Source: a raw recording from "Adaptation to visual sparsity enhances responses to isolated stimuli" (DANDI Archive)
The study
The authors image genetically targeted neurons of the motion-vision pathways in the optic lobe of living, head-fixed Drosophila by two-photon microscopy while the fly views light and dark patterns. They ask whether and how these neurons adapt to stimulus sparsity, that is, whether contrast changes are rare and isolated or dense.

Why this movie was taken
It is one of many recordings, made across cell types of the ON (brightening) and OFF (darkening) pathways; it was not chosen for what it shows and may be uneventful. A SPARC-labelled subset of direction-selective T4/T5 neurons (R59E08 SPARC-I-GC6f; R42F06; nSyb-PhiC31) expresses GCaMP6f, brighter with more calcium, in a 2-7 day old female. One optical plane. Top: fluorescence. Bottom: difference from each pixel's median in this clip (grey none, white brighter, black dimmer). The clip is one minute from 8.1 min into a 17 min recording; 4 raw frames are averaged per frame, about 0.31 s apart at the stated 13 frames/s (the file also carries a conflicting rate of 3). Background subtracted, smoothed, fixed contrast; bleaching uncorrected. Speckle is photon noise, paired black and white edges may be tissue motion, faint stripes stray stimulus light. Stimulus identity and times, and scale, are not recorded; orientation may be rotated or mirrored.

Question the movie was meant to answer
Does calcium in the labelled neurons change during visual stimulation, and if so where, when and in which direction?

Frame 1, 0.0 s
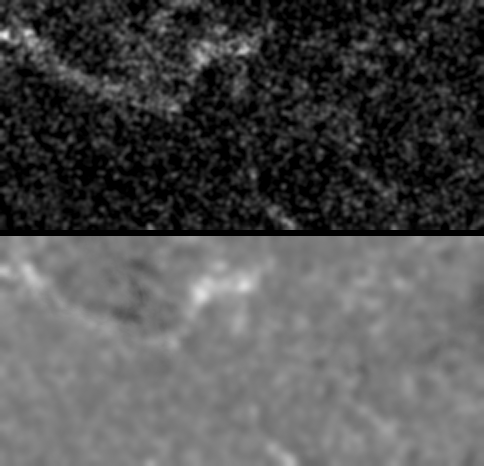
The labelled cells are T4 and T5, the neurons that first carry direction-selective motion signals in the fly's visual system. T4 dendrites gather ON input in the medulla and T5 dendrites gather OFF input in the lobula; both send axons to the lobula plate, where four layers each receive a preferred direction. When an edge moves the preferred way, excitatory input depolarises the dendrite, calcium enters, and GCaMP6f brightens, lagging and outlasting the voltage change. SPARC labels only a random subset of cells, so individual neurites can stand apart. The experiment asks whether their responses depend on how sparse the contrast changes are.

At this moment a few neurites carry weak signal: a thin curved band, a brighter cluster beyond its tip, and fainter short segments deeper in the tissue. Whether these are dendrites, axons or terminals cannot be told from one plane. The cluster and the outer end of the band sit above their clip median, which could mean calcium is already raised there. However, dimmer patches border the band on its inner side, so a shift in tissue or focus could contribute, and uncorrected bleaching would favour early frames. Elsewhere the signal is mostly noise, and no response can yet be tied to a stimulus.

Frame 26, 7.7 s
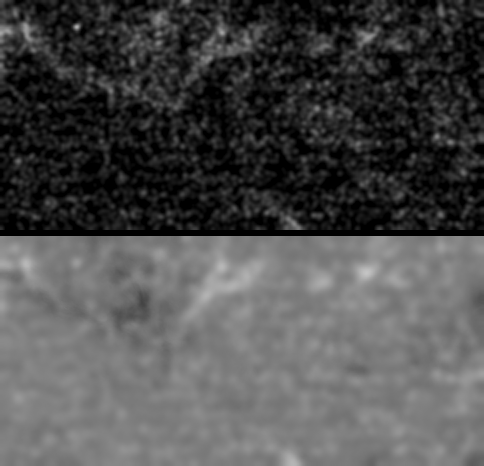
Labelled T4/T5 neurites brighten briefly in turn, a pattern that suits calcium pulses at least as well as movement. The cluster beyond the band's tip peaks at 2.8, 4.9 and 5.8 s and more weakly at 7.7 s, and the band rises with it. Each time, neurites farther along the same strip, toward the far corner of the field, peak about 0.6 s earlier. The deep segment keeps its own time: it is bright at 0.9, 4.3, 5.2 and 7.1 s, and at 4.3 s the cluster and band are near their lowest. A simple loss and return of focus across the whole field would not alternate like this.

An edge crossing the eye would excite T4/T5 cells one after another, because each views its own patch of space. A tilted sheet of neurites rocking through the imaging plane could also light up in order, so calcium is probable rather than proven. The dark border beside the band compares it with its usual position in the clip, so it shows an offset but not a movement at that moment. The cluster ends weaker than at the start but still above its median. No stimulus record ties these pulses to vision.

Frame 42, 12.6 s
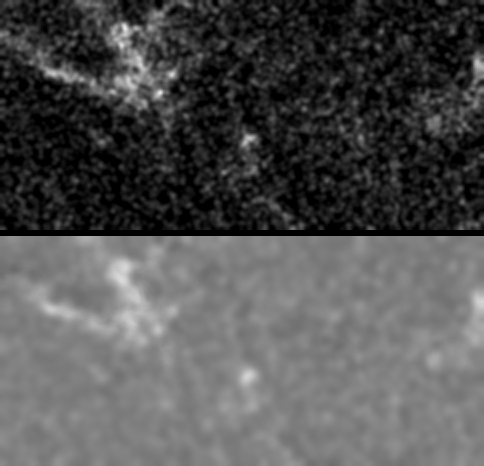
The T4/T5 neurites fall almost silent, then a different arbor switches on where the band meets a second, steeper branch. From about 8.0 to 9.5 s every labelled structure is at or near its lowest. The faint stripes of stray stimulus light are strong from 7.7 to 9.5 s and weaken at 9.8 s, just as the band and junction begin to rise. The quiet spell and the switch-on may therefore mark a change in what the fly is shown, although stripes do not tell us which pattern it saw.

The brain also really moves here. A faint patch of tissue well away from the arbor changes position between about 10 and 12.6 s, and the band moves the same way. Movement may therefore bring this arbor into the plane, with calcium adding to its brightness. The band is blurred at 10.2 s and sharp by 11.1 s, dips at 12.0 to 12.3 s, and at 12.6 s the junction is about five times brighter than at 9.2 s. The cluster beyond the band's tip does not return. A spot deeper in the tissue and a patch at the far edge also appear by 12.6 s.

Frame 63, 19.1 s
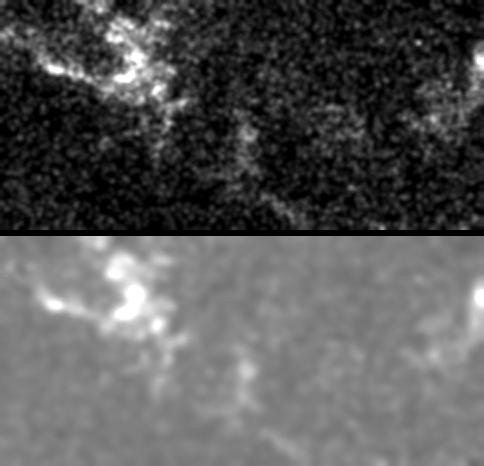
Activity in the T4/T5 arbor probably builds over this interval, and it begins to spread as an ordered wave. The junction brightens at 13.2 s, sinks to about two-thirds of that by 14.8 s, exceeds it at 16.0 s and is brightest at 19.1 s. Its main swellings keep their places while their brightness changes, as expected if GCaMP6f reports changing calcium in varicosities or terminals. The band and the compact spots beside the junction rise with it.

The far-edge patch is not independent of the arbor. It flares at 14.8 s while the junction is dim, but that is about 1.5 s after the junction's 13.2 s peak, and the tissue between them brightens at 14.2 s. A clearer sequence ends the interval: the junction rises, a ring-shaped cluster farther out peaks near 18.8 s, and the far edge flares at 19.1 s. T4/T5 cells viewing neighbouring parts of the scene would respond in such an order to a moving edge, whereas an axial wobble of tilted tissue could mimic it. The small fork below the junction is part of this arbor and not the forked process seen at 7.7 s, which lay beyond the band's tip. The stimulus remains unknown.

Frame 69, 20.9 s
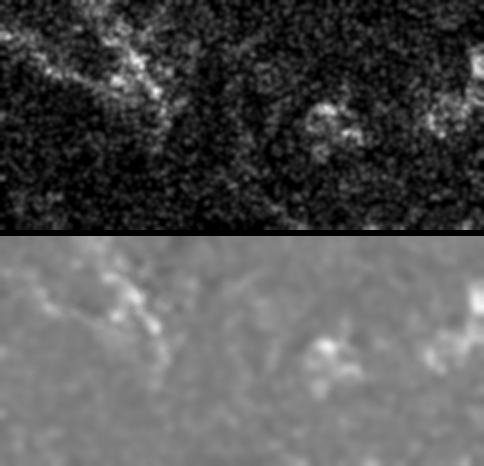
A ring-shaped T4/T5 cluster between the arbor and the far-edge patch flares as part of a repeated outward sequence. The junction and band peak at 19.1 s, the ring brightens within one sample at 19.7 s, and the far-edge patch strengthens from 20.0 to 20.6 s. The ring had already brightened at 18.5 to 18.8 s and then faded, so this is a second flare and not a first appearance. It remains bright to 20.9 s.

Each structure lights up where it lies, and the delay grows with distance from the junction, about 0.6 s to the ring and somewhat more to the far edge. That order fits an edge passing across cells with neighbouring receptive fields. A tilted layer rising through the plane could produce the same order, so calcium is the better explanation but not the only one. The junction and band fall together at 20.9 s while the ring and the far edge are still bright, which places them at the trailing side of the wave. This does not require separate tissue movements. The curved process in the deeper tissue fades with the junction, so it probably belongs to the same early group.

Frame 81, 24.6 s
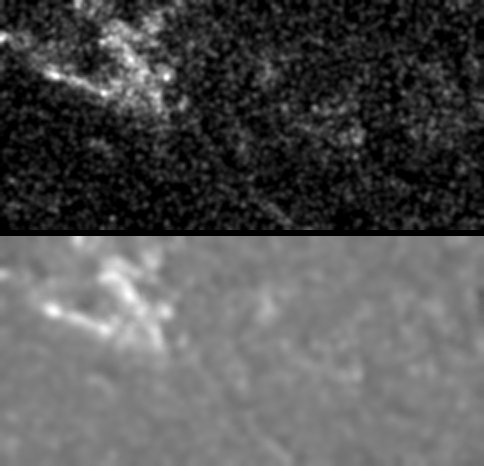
The T4/T5 neurites again brighten in order from the junction outward, which makes a sequential response more likely than a rocking brain. The junction is high at 21.8 s together with the curved process. The ring is raised from 21.8 to 22.5 s, when a spot at the deep edge also flashes, and the far-edge patch peaks between 22.5 and 23.1 s. The patch, dim at 22.2 s, therefore rises in its turn as the junction is already falling.

The junction and band sink to their lowest at about 23.4 s and recover by 24.6 s as a sharp fork, while the patch declines almost to its median. The fork returns in its usual place, so displacement is not needed to explain its dimming. A change of focus remains possible because its fine structure blurs as it dims. Rocking through a tilted layer should also sweep back the other way, and no clear return sweep is visible. The pulses last only a few tenths of a second, brief for GCaMP6f, so movement may sharpen some of them. A visual cause cannot be assigned without stimulus times.

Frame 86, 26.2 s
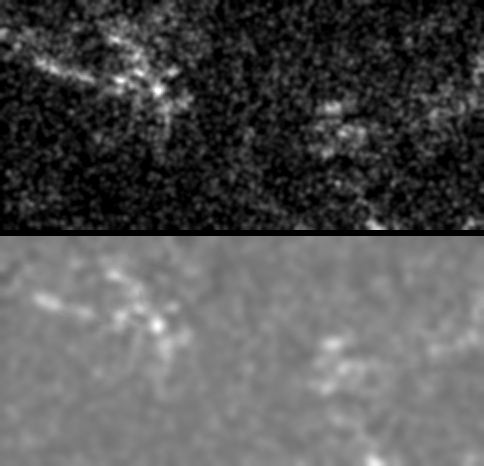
One wave of T4/T5 signal leaves the junction here and reaches the ring. The fork dims by 25.2 s, then the junction peaks at 25.8 s with its thin downward process, which was already faintly visible and so was not newly grown. Within one sample, by 26.2 s, the junction weakens as the ring brightens in clumps and a spot at the deep edge lights up. The ring and that spot brighten together, as they did at 22.5 s, so they probably respond as one group.

The far-edge patch is raised at 25.5 and 25.8 s, roughly a second after the fork's recovery at 24.6 s, so it may belong to the preceding wave and need not mark a shared rise with the junction. The arbor keeps its position and layout throughout. This favours calcium passing between groups of cells with neighbouring fields of view over whole-brain displacement, though small axial movement could still contribute to the blur at 25.2 s. No visual response can be assigned without stimulus times.

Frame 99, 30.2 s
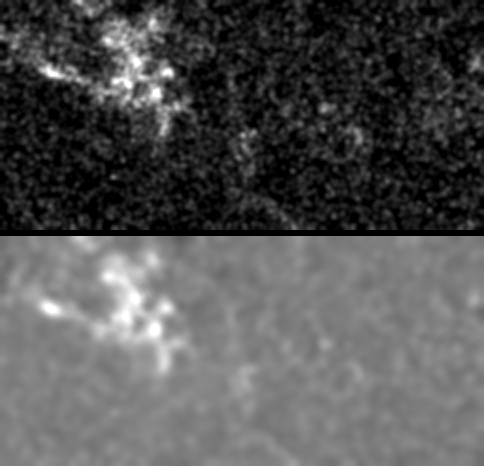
Two more waves of T4/T5 signal reach the far edge, and the junction arbor brightens again at the end. After the ring's flare at 26.2 s, the inner part of the far-edge patch lights at 26.5 s and its outermost spot at 26.8 s, so the signal advances stepwise across the tissue. The next wave is just as clear: the junction is high at 28.0 s, the ring and deep-edge spot flash at 28.6 s, the patch fills at 28.9 s and its outer spot peaks at 29.2 s. The trip from junction to edge takes about 1 to 1.2 s both times.

The repeated order and speed, with each structure staying in place, are what an edge sweeping over a row of T4/T5 receptive fields would produce. A layer tilted to the imaging plane and pushed through it could imitate this, especially if it returned too fast to be sampled. At 30.2 s the junction is brighter and broader than at any point since 26.2 s, with its main spots and downward process in the same positions. Its calcium is probably higher, although this is not its strongest signal of the clip. The ring is faint then, as expected if it responds later.

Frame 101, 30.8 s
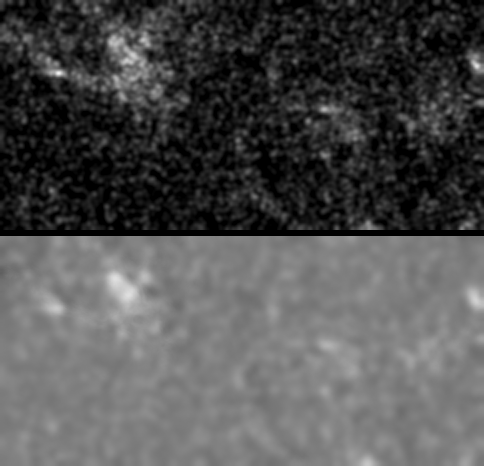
The T4/T5 arbor at the junction dims over about 0.6 s as the signal begins to move outward again. By 30.5 s its compact spots give way to an oblique process running into the downward one, and a spot lights at the deep edge. By 30.8 s the junction is hazy, with about a third of its signal lost, while the ring cluster rises and the far-edge patch starts to recover. The same order followed the junction peaks at 25.8 and 28.0 s, so this is better read as the trailing side of another wave than as the brain jumping between positions.

GCaMP6f could fall that far in this time. Swellings with large calcium signals may fade first and leave the fainter connecting processes visible, which would change the apparent pattern. Slight defocus could do this too, and the loss of the downward process at 30.8 s favours some contribution from movement. The arbor as a whole does not shift sideways. The higher calcium suggested at 30.2 s therefore remains plausible, without a known stimulus.

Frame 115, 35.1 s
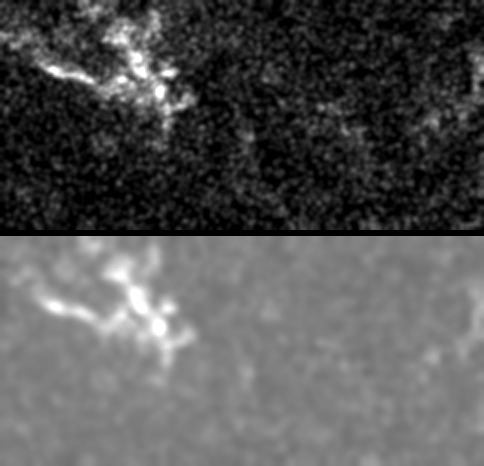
The T4/T5 arbor pulses three times, and waves continue to run from it toward the far edge. After a weak, hazy spell near 31.4 s the junction peaks at 32.6 s, and the far-edge patch follows at 33.5 s. A second junction peak at 33.2 s is followed by the ring at 33.8 s and the patch at 34.2 s. The delays match the earlier waves, although the pulses come at irregular intervals. Irregular timing is possible for a stimulus built of scattered contrast changes, but none is recorded.

At 35.1 s the arbor is bright and sharply defined, about as strong as at 19.1 s. Comparing it with 33.5 s, when the spots and the lower fork lie in almost the same places, the middle of the band has roughly doubled and the steeper branch has gained, whereas the main junction spot hardly changes. Focus alone should raise neighbouring structures more evenly, so a local calcium rise is likely. The display is close to its ceiling at the main spot, which limits that comparison. Haze at 32.9 and 34.5 s shows that focus may also vary. The far edge is fading as the arbor peaks, so the field does not respond as one.

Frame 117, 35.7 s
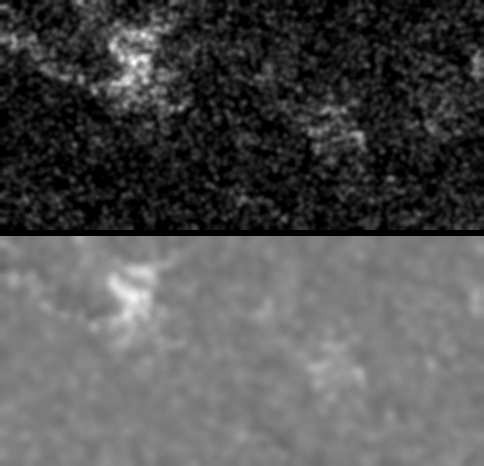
Signal in the T4/T5 arbor falls in two steps and then appears in the ring, so another outward wave is probably under way. By 35.4 s the band and steeper branch are dimmer while the layout and the main junction spot hold, which fits the end of a brief calcium transient in part of the arbor. A neighbouring spot and the fork's side twig fade as well, so a slight focus change could look similar.

By 35.7 s the main spot has lost more than half its signal and the downward process has gone, leaving a broad clump around the steeper branch. The outer band loses about two-thirds of its signal in a single sample, very fast for GCaMP6f, and fine structure blurs with it. Axial movement therefore probably adds to this second step. At the same time the ring cluster brightens, 0.6 s after the junction's peak, which is the delay seen in earlier waves. Movement and a travelling response are not exclusive, and both may be present here.

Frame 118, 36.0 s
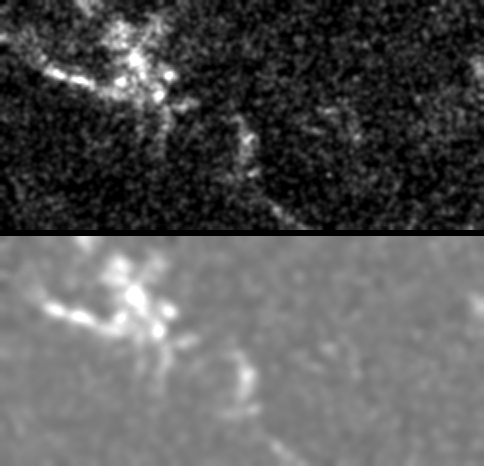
The T4/T5 arbor at the junction recovers within one sample, about 0.3 s, to one of its strongest states so far. The clump of 35.7 s resolves into compact spots, probably varicosities or terminal swellings, with a continuous bright band, two thin downward processes and a side twig. Such complete return of detail points to refocusing for part of the change, and calcium may be raised as well because the spots and band are as bright as at 19.1 or 35.1 s.

The curved process and the deep segment brighten at the same moment, as they did with the junction at 30.2 s, so these neurites form an early group that acts with the junction. The ring sinks to a few faint spots, consistent with its turn having passed. A recurring combination need not mean that the brain has returned to one position, because a repeated stimulus would also recruit the same cells together. The stimulus itself remains unknown.

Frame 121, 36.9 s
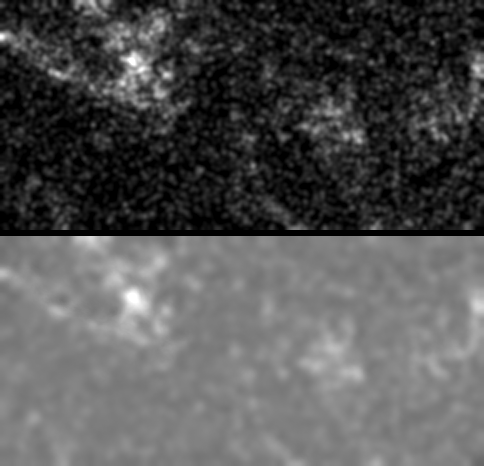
The T4/T5 signal passes from the junction to the ring and on toward the far edge, repeating the outward wave. The arbor is bright at 36.0 s, the ring peaks at 36.6 s, and the far-edge patch is rising by 36.9 s as the junction fades. The early group, the deep segment and curved process, is still visible at 36.6 s, so neighbouring groups overlap in time and do not simply switch.

Within the arbor, the downward processes go first, the band dims at 36.3 s and partly recovers at 36.6 s, and compact spots then lie along an oblique process that dissolves into haze by 36.9 s. The sequence resembles that from 30.2 to 30.8 s. Uneven calcium decay, with different neurites active for different lengths of time, could reproduce this order, and so could a repeated small change of focus. The order between separate structures is firmer evidence for activity than the changing texture of one arbor. No stimulus can be assigned.

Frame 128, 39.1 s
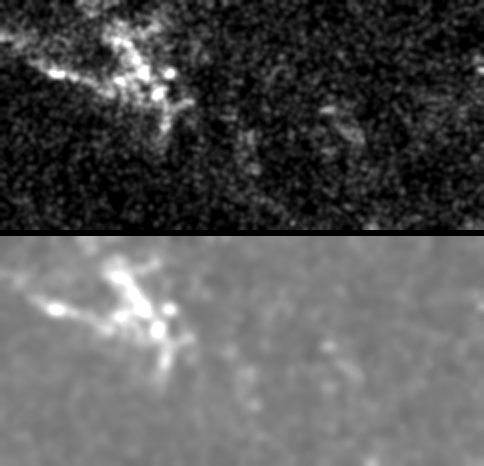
One wave of T4/T5 signal finishes at the far edge, then the junction arbor climbs to its highest level so far. The far-edge spot flares at 37.5 s, about 0.9 s after the ring and 1.5 s after the junction peak at 36.0 s. The junction has a smaller peak at 37.2 s and by 37.5 s is reduced to a thin oblique process with a few spots.

From 38.2 s the arbor strengthens over about a second: haze gathers into spots, then into compact, probably varicose swellings with a forked lower process by 39.1 s. The deep segment and curved process are bright at 38.5 s, as expected of the early group, and weaken a little by the peak. All swellings lie where they did at 36.0 s, and a rise spread over several samples suits calcium accumulating in the neurites. Better focus could account for part of the sharpening. At 39.1 s the ring and far edge are only slightly raised. The stimulus is not recorded.

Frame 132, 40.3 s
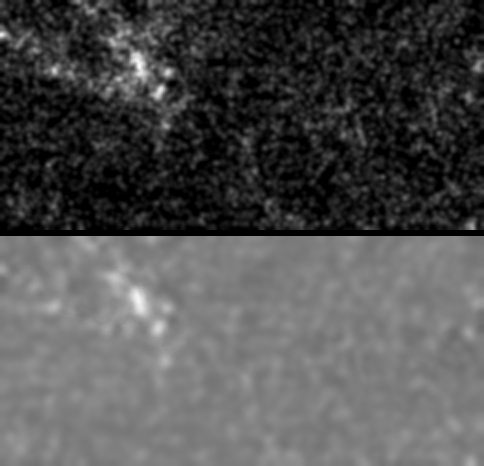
Calcium probably falls in the T4/T5 arbor over this 1.2 s, and the usual outward wave does not follow. The junction peaks at 39.1 s, yet the ring stays weak and fades and the far-edge patch remains low, in contrast with the earlier peaks. From 40.0 s the faint stripes of stray stimulus light strengthen abruptly, so what the fly sees may be changing at this moment.

By 39.4 s the whole arbor is dimmer, and its compact spots give way to an oblique process running into the lower fork. It is a hazy clump from 39.7 to 40.0 s, which suggests some loss of focus. By 40.3 s the main junction spot, its neighbour and part of the steeper branch lie almost where they did at 39.1 s, at roughly half to four-fifths of their display brightness. The same layout at lower brightness is what falling calcium should leave. The band is broken up as well, so incomplete refocusing could contribute.

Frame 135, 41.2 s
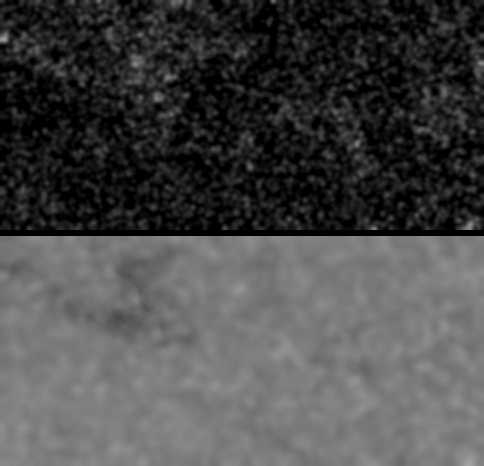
The T4/T5 arbor goes quiet within about a second, most likely because its calcium falls. The junction's signal drops by more than a third between 40.3 and 40.6 s and by about two-thirds by 41.2 s. The band, spots and downward process all decline, and the ring and far edge are already low. The fall begins just as the stray-light stripes return, so the activity may have ended with a change of stimulus, although the stripes do not say what was shown.

The arbor does not move away sideways as it dims. Three faint spots at 41.2 s still lie close to the positions they held at 40.3 s, which suggests the same neurites at much lower brightness. A drop of this size could also follow a step out of focus, and the broad haze at 40.6 s allows that for part of it. Bleaching is too slow to explain a one-second fall. The last well-defined junction activity of this run therefore probably ended here, with focus change as the main alternative.

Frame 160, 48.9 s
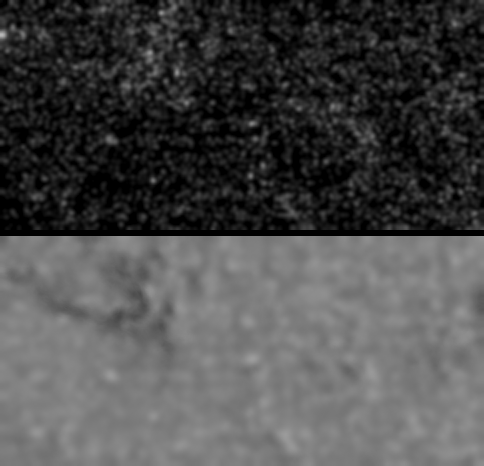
The T4/T5 arbor stays quiet for nearly 8 s, while the cluster beyond the band's tip flashes once. At 42.5 to 43.1 s that cluster rises and falls, peaking at 42.8 s with a weaker rise in the band and junction. Faint signal appears a little farther out along the strip just before it. This resembles the order seen in the first 7.7 s, toward the cluster, and a pulse this local is a good candidate for calcium.

Until about 47.5 s the band and junction keep their earlier position and layout at roughly a fifth of their former brightness, and faint tissue elsewhere loses little or none. A general loss of light or bleaching therefore cannot explain the quiet spell, and sideways movement cannot either. Low calcium is the simplest reading, with a small step in depth as the alternative. The brain does move near 47.6 to 48.0 s: the band and the fainter tissue shift back toward the inner side and the spot at the far edge disappears. At about this time the deep segment and two spots in the ring show briefly. Stray-light stripes are present throughout, so a stimulus may be running, but its content is unknown.

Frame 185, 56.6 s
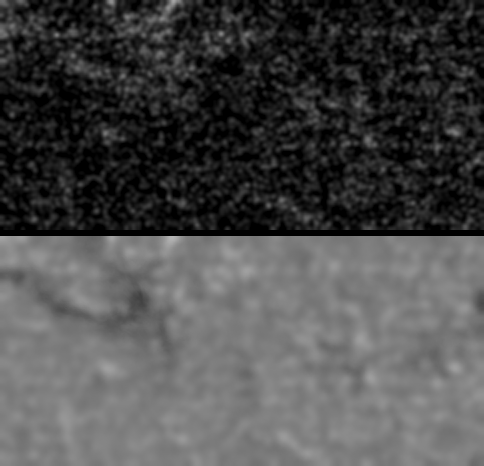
T4/T5 neurites along the strip between the far corner and the band's tip light up in sequence, probably a repeated calcium response. At 51.4 s a clump in the far corner brightens, the signal spreads inward over 51.7 to 52.0 s, and at 52.3 s it reaches the same cluster that was bright at the start. The band rises with the cluster. The sequence returns from 52.9 to 53.8 s and from 55.4 to 56.0 s, each taking 0.6 to 0.9 s. Another flare near the corner, at 54.2 to 54.5 s, is not followed by the cluster. This strip is separate from the far-edge patch.

The waves run inward, opposite to those that left the junction between 12 and 39 s, and use largely different neurites. In other flies, motion in different directions activates T4/T5 terminals in separate sublayers of the lobula plate (PMC5047565), so these could be cells of another preferred direction. That is a guess, because the plane also sits nearly where it did in the first 7.7 s and the anatomy is unlabelled. A tilted layer moving through the plane remains possible. The junction arbor stays below its median, with small pulses when the cluster peaks.

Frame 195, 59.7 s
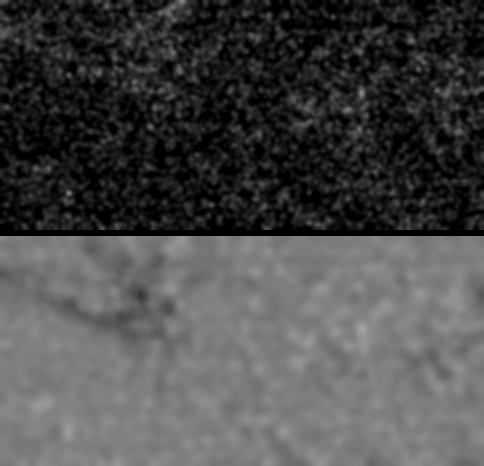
A last inward wave crosses the T4/T5 neurites, then they fall quiet. The far corner lights at 56.9 s, compact spots partway along the strip at 57.2 s, and the cluster near the band's tip at 57.5 s. The cluster is still bright at 57.8 s, when the band and the process above the junction also brighten. It is the same cluster that was bright at the start of the clip. The passage takes about 0.6 to 0.9 s, as in the earlier inward waves, and each group brightens in its own place. This supports sequential calcium signals in cells viewing neighbouring parts of the scene, though an axial movement of tilted tissue could still imitate it.

From 58.2 to 59.7 s the signal fades and little exceeds the noise, although the stripes of stray stimulus light continue. They have been present since 40.0 s and so do not mark a new event at 58.2 s. The clip therefore ends with repeated, ordered pulses that probably report calcium, but with no stimulus times to prove that they are visual.

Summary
T4 and T5 neurons compute motion direction: T4 dendrites take ON input in the medulla, T5 dendrites OFF input in the lobula, and both send axons to the lobula plate. Preferred motion depolarises them and admits calcium, which GCaMP6f reports. SPARC labels only some cells, so single neurites stand out, though dendrites and terminals could not be told apart here.

Two sets of neurites were bright at different times. In the first 8 s, a band and a cluster beyond its tip pulsed. After a quiet spell an arbor where the band meets a steeper branch switched on at about 10 s and stayed active until about 40.3 s, with its strongest peaks at 19.1, 36.0 and 39.1 s. During that time signal repeatedly passed from the junction to a ring-shaped cluster after about 0.6 s and to the far edge after 0.9 to 1.2 s. The arbor then went quiet in place. The first cluster flashed at 42.8 s, and from 51.4 to 57.8 s waves ran the opposite way, from the far corner to that cluster.

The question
Calcium probably did change, but a visual cause cannot be proven. The best evidence is the fixed order of brightening in separate structures that stay in place, and the fall after 40.3 s to about a fifth of the earlier brightness with the same layout, while faint tissue nearby dimmed little. The rise near 10 s and the fall near 40 s both coincide with changes in the stray stimulus light, which suggests a stimulus link without showing what the fly saw. The brain also moved, clearly between about 10 and 12.6 s and near 48 s, and some very abrupt dips, such as at 35.7 s, look like lost focus. The pulses were briefer than the one-to-two-second transients in another fly with the same labelling. A tilted layer moving through the plane remains the main alternative, although it should also sweep back, and no clear return was seen. No field-wide simultaneous response appeared, and nothing can be said about stimulus sparsity.

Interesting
1. Waves ran outward from the junction between 12 and 39 s and inward toward the cluster at the beginning and end. These could be cells with different preferred directions, since T4/T5 terminals in other flies respond in separate sublayers (PMC5047565). Confidence is moderate for the order and low for this cause. Edges moved in known directions, with a calcium-insensitive red marker and several planes imaged, would decide it.

2. The arbor's active spell lasted about 30 s, began as the stray-light stripes weakened and ended as they returned. It may be one stimulus block. The stripes were also weak in the first 7 s, when the arbor was quiet, so they are not a simple switch. The recorded stimulus times would test this directly.

3. The waves came at irregular intervals. Scattered edges could cause this, and so could bouts of body movement that shift the brain. Filming behaviour while tracking brain position in three dimensions would separate the two.

